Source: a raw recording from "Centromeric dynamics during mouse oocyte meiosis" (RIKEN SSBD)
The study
A collection of confocal time-lapses of mouse oocytes in meiosis, covering SUMO, PIAS ligases, Sgo2 and PP2A at centromeres, and centromeric cohesion.

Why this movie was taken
It is one of several recordings of oocytes expressing PP2A-B56-mNeonGreen, made to follow this phosphatase fusion through meiosis. Green is the fusion (which B56 isoform is not stated); magenta is H2B-mCherry, marking chromosomes. No drug or other treatment is stated. Single panel, 30 µm field, 0.068 µm per pixel; 234 frames about 4.3 min apart, 0 to 1002 min. The meiotic stage at the first frame is not recorded, so time zero is only the start of this file. Each frame is a maximum projection of 10 planes 2.7 µm apart, so depth is lost and objects at different heights can overlap. Frames are smoothed (gamma 0.8), with one fixed contrast per channel, so a weak channel may show mostly background; bleaching is uncorrected. Three frames are missing and black. Jumps of the whole field are probably microscope re-centring. The recording was not chosen for what it shows and may be uneventful.

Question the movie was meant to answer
Where is PP2A-B56 relative to the chromosomes, and do its location and level change as the oocyte goes through meiosis?

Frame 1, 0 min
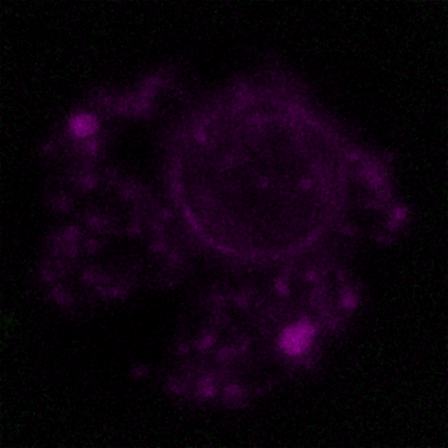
A fully grown mouse oocyte waits in prophase I with its duplicated homologues paired by crossovers as bivalents, inside a large nucleus, the germinal vesicle. When Cdk1 is activated, the envelope breaks down, the chromosomes condense and a spindle captures them. At anaphase I, separase cleaves Rec8 cohesin along the arms, but centromeric Rec8 must survive to hold sister chromatids together until meiosis II. In other work, Sgo2 recruits PP2A-B56 to centromeres, where the phosphatase keeps Rec8 dephosphorylated and resistant to separase; B56 also helps stabilise kinetochore–microtubule attachments (PMC7072534). The movie asks when and where the PP2A-B56 fusion gathers on chromosomes.

This oocyte most likely still has an intact germinal vesicle. H2B-mCherry marks diffuse, uncondensed chromatin across a roughly 24 µm area, with no separate bivalents. Part of the chromatin forms a thin rim around a dark sphere about 11 µm wide, the size of the nucleolus. Such a rim is typical of the surrounded-nucleolus state of transcriptionally quiet, meiotically competent oocytes. The brightest compact masses are probably chromocentres, clusters of pericentromeric heterochromatin. PP2A-B56-mNeonGreen is faint but not absent: the cytoplasm carries a weak signal, while the nucleus is darker still. The envelope therefore keeps most of the phosphatase fusion away from the chromosomes, which fits the lack of any focus at the chromocentres or on the rim.

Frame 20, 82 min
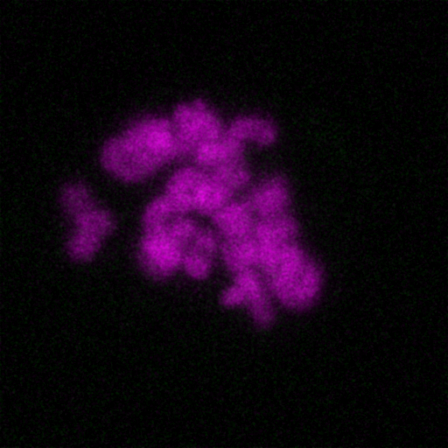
The oocyte has resumed meiosis. Germinal vesicle breakdown probably began between 39 and 47 min, which confirms the earlier reading of an intact nucleus. Until about 30 min the chromatin kept its prophase arrangement around the nucleolus, then brightened and drew into thicker strands. PP2A-B56 stayed shut out of the nucleus until 39 min. Within the next four minutes it entered, and at 43 min it filled a round space about 25 µm wide, clearly above the cytoplasm. It probably entered either by import, perhaps as Cdk1 became active, or through an envelope that had just become leaky. Its excess over the cytoplasm could reflect accumulation, or simply the scarcity of organelles in the former nucleus, so the two routes cannot be separated.

By 47 min the filled space had shrunk to about 20 µm and lost its smooth outline, as expected once the envelope opens, and the diffuse pool then faded gradually until about 70 min. By 56 min the nucleolar rim had also vanished, and the chromatin had collapsed into one dense mass. That mass then resolved into chunky bodies, probably condensing bivalents, still crowded and overlapping at 82 min, with no metaphase plate. PP2A-B56 still forms no detectable centromeric foci, so any recruitment is below detection or comes later.

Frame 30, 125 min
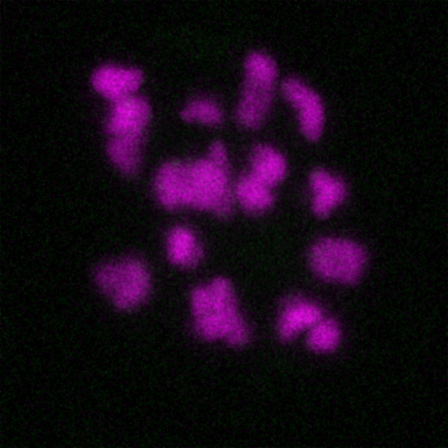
The bivalents have individualised and are spreading outward, the early prometaphase step that follows envelope breakdown. The crowded mass loosened until about 95 min, then broke up faster. By 116 min short rods, bent crescents and V-shaped bodies stood apart, as expected of compact homologue pairs still linked by chiasmata. The last central cluster then dispersed, and by 125 min the chromosomes reach across about 20 µm, leaving a gap near the middle. Fewer separate bodies than the 20 expected bivalents are visible, so some still touch or overlap in projection.

In other mouse oocyte work, microtubules first assemble into an apolar, spherical spindle, and its bipolar sorting by the kinesin KIF11 lets chromosomes move along its surface toward the future equator, where they form a belt (PMC12457643). Such a spindle probably explains the dispersal, although microtubules are unlabelled here. No metaphase plate has formed.

PP2A-B56 now shows its first, very faint sign of gathering on chromosomes. One or two spots at bivalent edges rise above noise at 116–120 min, and several do so by 125 min, while nothing comparable appears in the cytoplasm nearby. Most bivalents still lack a visible focus, so recruitment has only begun.

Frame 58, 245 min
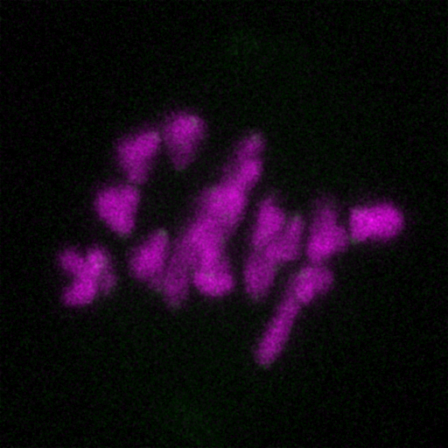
The oocyte is probably turning its ball of microtubules into a bipolar spindle and starting to biorient its bivalents. The scattered chromosomes first formed an open ring, then by 185 min many were slender rods lying roughly parallel. By 245 min they form a tilted belt about 23 µm across, with several stretched roughly along one axis, as expected when kinetochores of homologues are pulled toward opposite poles while chiasmata resist. Compact bodies at the belt's edges, some turned differently, show that alignment is incomplete, so this is still prometaphase.

PP2A-B56 gathers steadily on the chromosomes through this interval. The few faint spots of early prometaphase are joined by more from 133 min, with close pairs on some bivalents, and their density roughly triples by about 200 min; by 245 min most sit at the edges and tips of bivalents. Mouse chromosomes are telocentric, so this fits centromeres or kinetochores. It also agrees with fixed mouse oocytes, where centromeric Sgo2 and PP2A are lower in early than in late prometaphase I (PMC12436617). Sgo2 and BubR1 both bind B56, so cohesin protection and attachment stabilisation cannot be separated here. Very faint haze on opposite sides of the belt, about 25 µm apart, may mark the spindle poles.

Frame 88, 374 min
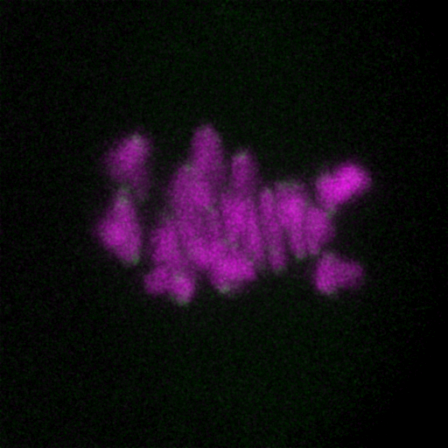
The oocyte is congressing and biorienting its bivalents, bringing them close to a metaphase I plate. Until about 310 min they kept changing places, with several well outside the main group. From 331 min they lined up in parallel, and by 374 min the belt had narrowed from about 23 to 18 µm, most bivalents stretched side by side along one axis. Stabilising attachments probably drive this, although microtubules are unlabelled. A few bodies remain loose at the belt's ends, so alignment is incomplete.

PP2A-B56 foci are now more numerous and clearer, concentrated at bivalent tips facing both presumed poles. One bivalent at the belt's edge has foci at both ends, about 4 µm apart, as expected for homologous centromeres under opposing pull. This strengthens the centromere/kinetochore reading, but Sgo2- and BubR1-bound pools remain inseparable. The paired haze suggested as poles is no longer distinct. The faint cytoplasmic signal fades beyond one end of the belt, perhaps at the oocyte's edge.

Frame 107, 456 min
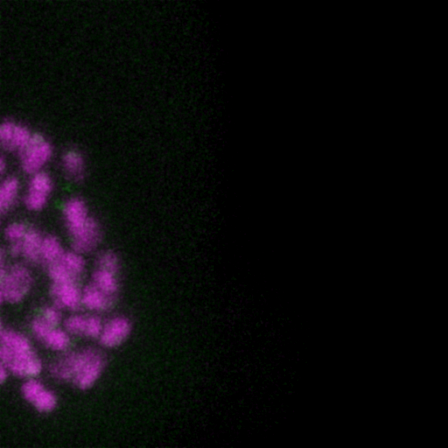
The oocyte finished gathering its bivalents into a metaphase-like plate, then turned the spindle so that its axis points roughly along the line of sight. The belt of parallel rods persisted until 400 min, broke into shorter bodies at 413 min, and by 443 min had become a disc about 15–17 µm wide. About 20 compact bodies fill it, close to the 20 bivalents expected, so this is an aligned plate seen nearly end-on, not bivalents scattering.

PP2A-B56 kept building up on the bivalents throughout: its mean chromosomal signal rose by about 40% from 374 to 447 min while H2B-mCherry stayed level. Foci lay at bivalent tips until 413 min, then over the bodies, as end-on centromeres would. Recruitment therefore peaks in late metaphase I.

At 452 min the disc keeps its size, but its bodies become smaller and more numerous and the foci dim, so homologues are probably beginning to part. At 456 min the chromosomes and oocyte edge have shifted together, which is field or oocyte displacement rather than spindle migration. Chromosomes now span about 20 µm and many look like small, two-lobed dyads, which supports anaphase I onset, although the field edge cuts the group. Faint PP2A-B56 spots now also lie between chromosomes, perhaps the first sign that the phosphatase is leaving them for the spindle.

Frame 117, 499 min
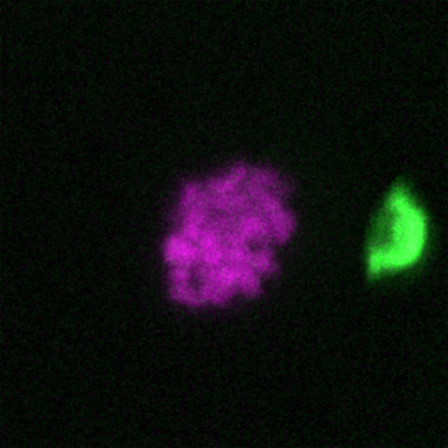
The oocyte has gone through anaphase I and is in telophase, with PP2A-B56 moving from the chromosomes to the spindle midzone. At 460 min dozens of PP2A-B56 puncta are strewn over about 17 µm, mostly between or beside small dyads rather than on them, with one group of dyads lying apart from the rest. This supports homologue separation at 452–456 min, and the spots then seen between chromosomes were probably early midzone signal. At 464 min about 20 compact bodies, probably one set of dyads, lie beside an arc of puncta without chromatin, likely the overlap zones of many antiparallel microtubule bundles.

By 473 min the puncta have merged into one crescent, which then brightens about tenfold by 482 min. After that its total signal holds roughly steady while it compacts, about 6.5–7 µm long. A furrow probably squeezes the midzone toward a midbody as the polar body forms, though no membrane is visible. In mitotic cells B56 binds the midzone motor KIF4A in anaphase (PMC7108865), a plausible anchor here.

The dyads pack into a 9–10 µm mass that loses detectable foci by 477 min, though weak protective PP2A-B56 could remain. The sister set, expected beyond the crescent, would lie outside the field.

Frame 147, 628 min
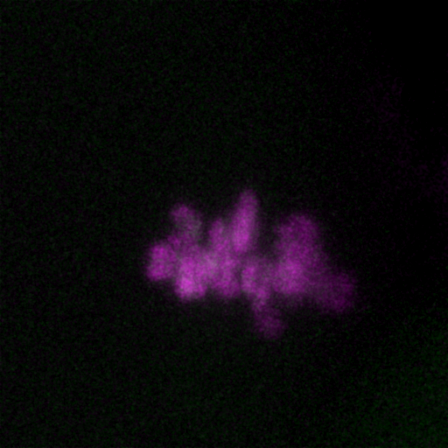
The oocyte enters meiosis II without rebuilding a nucleus: its dyads stay condensed, separate, then gather toward a metaphase II plate. By 520 min rods push out from the packed mass, and by 542 min they scatter over about 18 µm, probably as a new spindle assembles around them. From 585 min they regroup, reaching a belt about 14 µm long with a few dyads protruding at 628 min, so this is prometaphase II. Renewed Cdk1 activity probably prevents decondensation.

PP2A-B56 returns to the dyads as the packed mass opens. Small foci, some of them close together, appear at about 512 min and sharpen at 520–555 min, often at the ends of single dyads, as centromeres of telocentric chromosomes would. As the belt forms they blur into patches. In other work most Sgo2 leaves the pericentromere at meiosis I exit and is recruited again toward metaphase II (PMC12436617), which could explain this return.

The PP2A-B56 midzone had thinned into a bent band about 8 µm long by 520 min, consistent with compression into a midbody. It then met the field edge, and since the chromosomes also shifted, its later absence does not show disassembly. From about 598 min a rounded body with more diffuse PP2A-B56 than the egg's cytoplasm enters the field, probably the polar body; faint H2B-mCherry at the field edge could be its chromatin.

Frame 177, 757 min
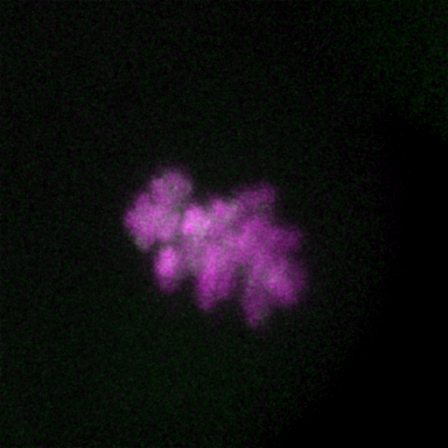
The oocyte holds its dyads in a metaphase II-like belt, with no sign of anaphase II. The belt stays about 12–15 µm long, but its order fluctuates: the dyads draw into a tighter wedge at 649 min, arch at 671 min, and stand as parallel rods by 735 min, then look looser and tilted at 757 min. Spindle rotation and dyads still adjusting their attachments could both contribute. In other work, Emi2 holds unfertilised eggs here by restraining the APC/C, and sisters stay joined because separase is kept inhibited; centromeric cohesin itself is not robustly protected during this arrest (PMC12436617).

The cytoplasmic signal ends along a curved edge several micrometres from the dyads, fitting a spindle kept beneath the cortex. At 637–662 min a bright, drawn-out mass of chromatin appears beside the egg, leaving a compact spot about 16 µm away at 671 min. Together with the nearby cytoplasm richer in PP2A-B56, this strengthens the polar-body reading; the chromatin then leaves the field.

PP2A-B56 keeps building up on the dyads as soft patches. Its excess over the surroundings rises by about four fifths between 628 and 757 min, while H2B-mCherry rises by less than a third, so better focus alone is an unlikely explanation. Without resolved paired foci, centromeric enrichment in the belt stays unproven.

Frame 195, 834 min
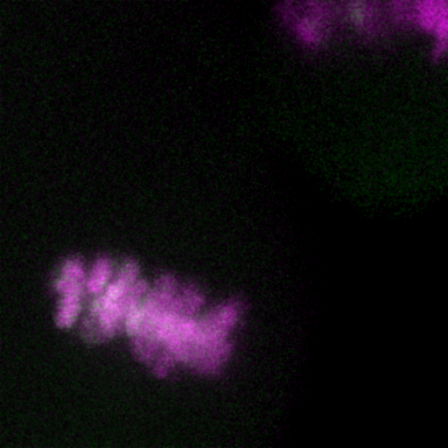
The egg stays arrested in a metaphase II-like state, and its dyads become better aligned. The belt was still loose at 770 min, with dyads jutting out along its flanks. By 834 min it has narrowed by about a quarter while staying about 13 µm long, with parallel rods at one end. Spindle microtubules probably improved the alignment, although rotation could also narrow the projection. No sister sets separate.

The first polar body now comes fully into view. Its clumped, irregular chromatin lies about 20 µm from the egg's plate, strongly supporting the earlier reading of anaphase I. At 804–813 min a bright PP2A-B56 crescent, about 5 µm long, borders this chromatin on the side facing the egg. It is probably the midbody remnant, suggesting that the phosphatase stays there for hours after telophase. The crescent then dims to less than half by 826–830 min and is not detectable at 834 min, though the polar body chromatin kept its brightness until 830 min. It may be dispersing, or have moved below the imaged depth.

PP2A-B56 on the egg's dyads remains in soft patches without resolved centromere pairs. The polar body's chromatin is about as bright in H2B-mCherry but carries less than half as much PP2A-B56, so the signal on the egg's dyads is not bleed-through and the phosphatase is probably retained specifically on chromosomes held in M phase.

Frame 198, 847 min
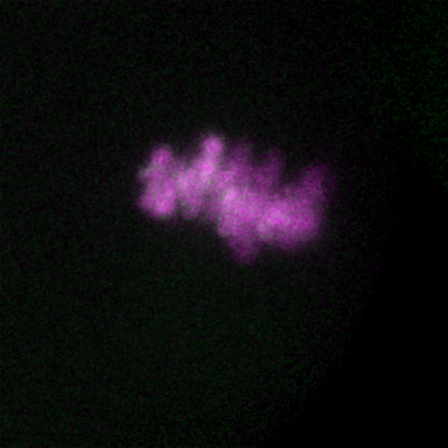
The egg stays arrested in a metaphase II-like state, its sister chromatids still held together. The dyad belt keeps its length of about 13 µm and never splits into two sets. Its flanks do change within minutes: single dyads jut out and the tidy parallel rods at one end become less distinct. This probably reflects small adjustments of dyads on dynamic spindle microtubules plus slight rotation, so the improved alignment at 834 min was not a lasting step.

The plate and the polar body shift together, and the polar body's chromatin leaves the imaged field. This is therefore displacement of the egg or the field, not spindle migration. Before leaving, the polar body's cytoplasm carried more diffuse PP2A-B56 signal than the egg's, perhaps because the fusion is more concentrated there, although depth could contribute.

PP2A-B56 remains on the dyads as soft patches without resolved pairs. Its presence does not show that it protects cohesin here, since inhibition of separase is enough to keep sisters joined during this arrest.

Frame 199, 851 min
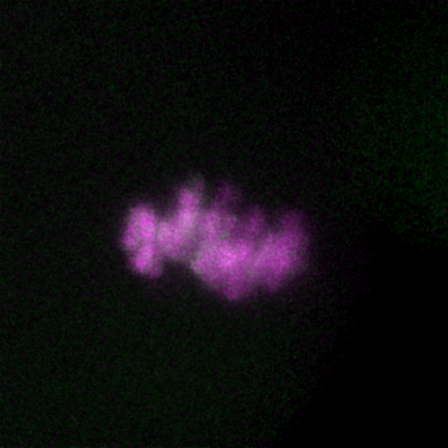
The egg remains arrested in its metaphase II-like state, and nothing in these four minutes suggests anaphase II. The belt stays about 13 µm long and the same protruding dyads can be recognised along its flanks, so sister chromatids are probably still held together. The belt tilts slightly less and one dyad juts out less, consistent with small spindle rotation or attachment adjustments.

The plate, the egg's edge and the polar body's cytoplasm move together by about 3–4 µm, so the egg or field was displaced again rather than the spindle migrating. This brings more polar body cytoplasm into view. Its diffuse PP2A-B56 again exceeds the egg's, supporting the earlier observation, though depth could still contribute.

PP2A-B56 on the dyads stays in soft patches, including faint ones at a protruding dyad's tip and along the opposite flank. They are too weak and unpaired to establish centromeric enrichment.

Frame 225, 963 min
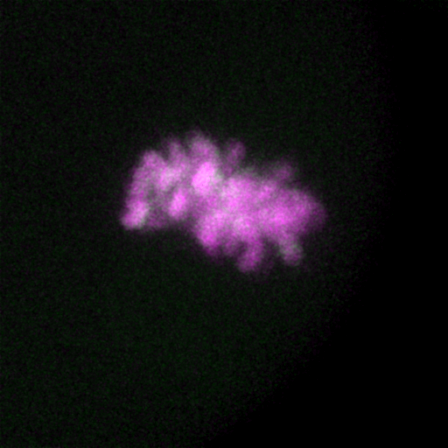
The egg is still arrested in its metaphase II-like state, about eight and a half hours after anaphase I. The dyads never part into two sets, so sister cohesion has most likely held, presumably because Emi2 keeps separase inactive. The arrested spindle is not still, though. The belt stays about 13–14 µm long but lies nearly level at 865 min, steepens to roughly 35–40° at 873–912 min, swings back to about 11° by 929 min, and tilts to about 30° again at 946 min, while the nearby egg edge changes little. This suggests the spindle rocks in place beneath the cortex, although whole-egg rotation could contribute. Individual dyads also jut out and rejoin the belt, as attachments are probably adjusted.

PP2A-B56 on the dyads becomes clearer from about 873 min, inside the belt and at the tips of a few protruding dyads. H2B-mCherry brightens at the same time, so better focus explains part of this, but from 851 to 963 min PP2A-B56 gains about twice as much in proportion, as expected if recruitment continues. Sister centromeres of bioriented dyads should lie near the plate's middle with arms pointing outward, so the tip patches may mark tilted dyads or non-centromeric signal. Centromeric enrichment remains unproven.

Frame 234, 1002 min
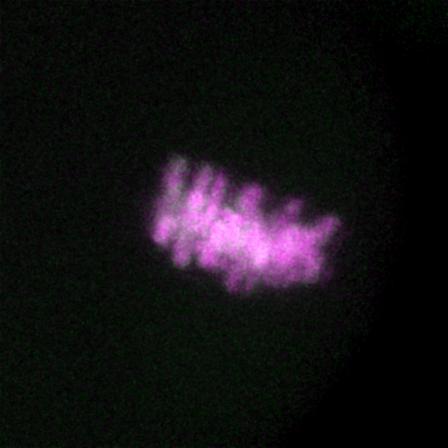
The egg ends the recording still arrested in its metaphase II-like state, about nine hours after anaphase I. Its dyads never separate into two sets, so centromeric cohesion has most likely held.

The spindle keeps rocking, though more gently: the roughly 13 µm belt steepens by 976–980 min, then flattens by 998 min. One dyad arm juts about 3 µm from the flank at 976 min and is shorter by 980 min, probably because its attachment or tilt changed. By 1002 min several arms stand parallel across the belt, as expected when centromeres sit at the plate and arms trail outward, though earlier order like this did not last.

PP2A-B56 stays in soft patches, strongest inside the belt and weaker along some protruding arms, without paired foci. Its excess on the dyads is now about three times that at 628 min, against a 1.6-fold rise in H2B-mCherry, so the phosphatase has most likely kept accumulating on chromosomes through the arrest. The clear changes in this oocyte were therefore gradual recruitment to bivalent tips in meiosis I, strong midzone accumulation, and a return to the dyads in meiosis II; centromeric enrichment within the metaphase II belt remains unproven.

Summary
A mouse oocyte must separate homologues in meiosis I while keeping sister chromatids joined until meiosis II. In other work, Sgo2 brings PP2A-B56 to centromeres, where it keeps Rec8 cohesin resistant to separase in meiosis I.

This oocyte began in prophase I, its chromatin forming a rim around the nucleolus and PP2A-B56 shut out of the nucleus. The fusion entered and filled the nucleus at 43 min, as the envelope began to break down (39–47 min), then faded until about 70 min. Bivalents condensed, dispersed by 125 min, formed a belt by 245 min and a metaphase I-like plate by 443 min. The first faint PP2A-B56 foci appeared on bivalents at about 116–125 min and strengthened steadily until about 447 min.

Anaphase I began at about 452 min. By 460 min PP2A-B56 had left the chromosomes as puncta in the presumed midzone, which merged into a crescent by 473 min and brightened about tenfold by 482 min. The dyads packed together without detectable foci, regained small foci from about 512 min, dispersed and regrouped without rebuilding a nucleus, and held a metaphase II-like belt from about 649 min. The egg stayed arrested until 1002 min, its sisters never visibly separating.

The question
The movie answers much of it. PP2A-B56 changes location with meiotic stage: excluded from the nucleus (0–39 min), diffuse in the nucleus (43 min), not detectable as foci at 82 min, then at bivalent edges and tips, probably centromeres or kinetochores, with rising signal (116–447 min). It is strongest at the midzone in anaphase and telophase I (460–542 min, until it meets the field edge), and returns to dyads as small foci (512–555 min) and then soft patches (to 1002 min).

Levels are supported in trend only. In meiosis I the chromosomal signal rises while H2B-mCherry stays level. In meiosis II it roughly triples from 628 to 1002 min against a 1.6-fold rise in H2B-mCherry. Polar body chromatin, about equally bright in H2B-mCherry, has less than half the PP2A-B56, so bleed-through does not explain it. Projection, focus, bleaching and display scaling still prevent exact comparison. Without a centromere marker or resolved sister pairs, centromeric enrichment in the metaphase II belt remains unproven. The movie does not test whether this phosphatase protects cohesion, and other work finds no robust protection during metaphase II arrest (PMC12436617).

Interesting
First, PP2A-B56 builds up at the midzone as separate puncta that fuse into one crescent, and a crescent still borders polar body chromatin at 804–813 min before dimming by 830 min. The phosphatase may regulate midzone bundling or abscission, then persist in the midbody remnant. I am confident of the accumulation, less of the later crescent's identity or why it dims. Tubulin and KIF4A imaging, KIF4A depletion and a B56 mutant unable to bind LxxIxE motifs would test this.

Second, the fusion crosses from exclusion to nuclear excess within about four minutes. This could be import near Cdk1 activation, or entry through a newly leaky envelope into a space poor in organelles; my confidence in either is low. A Cdk1 inhibitor, faster imaging and an inert dextran of similar size would separate them.

Third, PP2A-B56 keeps accumulating on dyads during the arrest and extends along some arms, while polar body chromatin holds much less. I am fairly confident of the rise, but not of its site: it could be centromeric signal blurred by overlap, or a non-centromeric pool. Centromere staining, endogenous tagging and Sgo2 depletion would help.

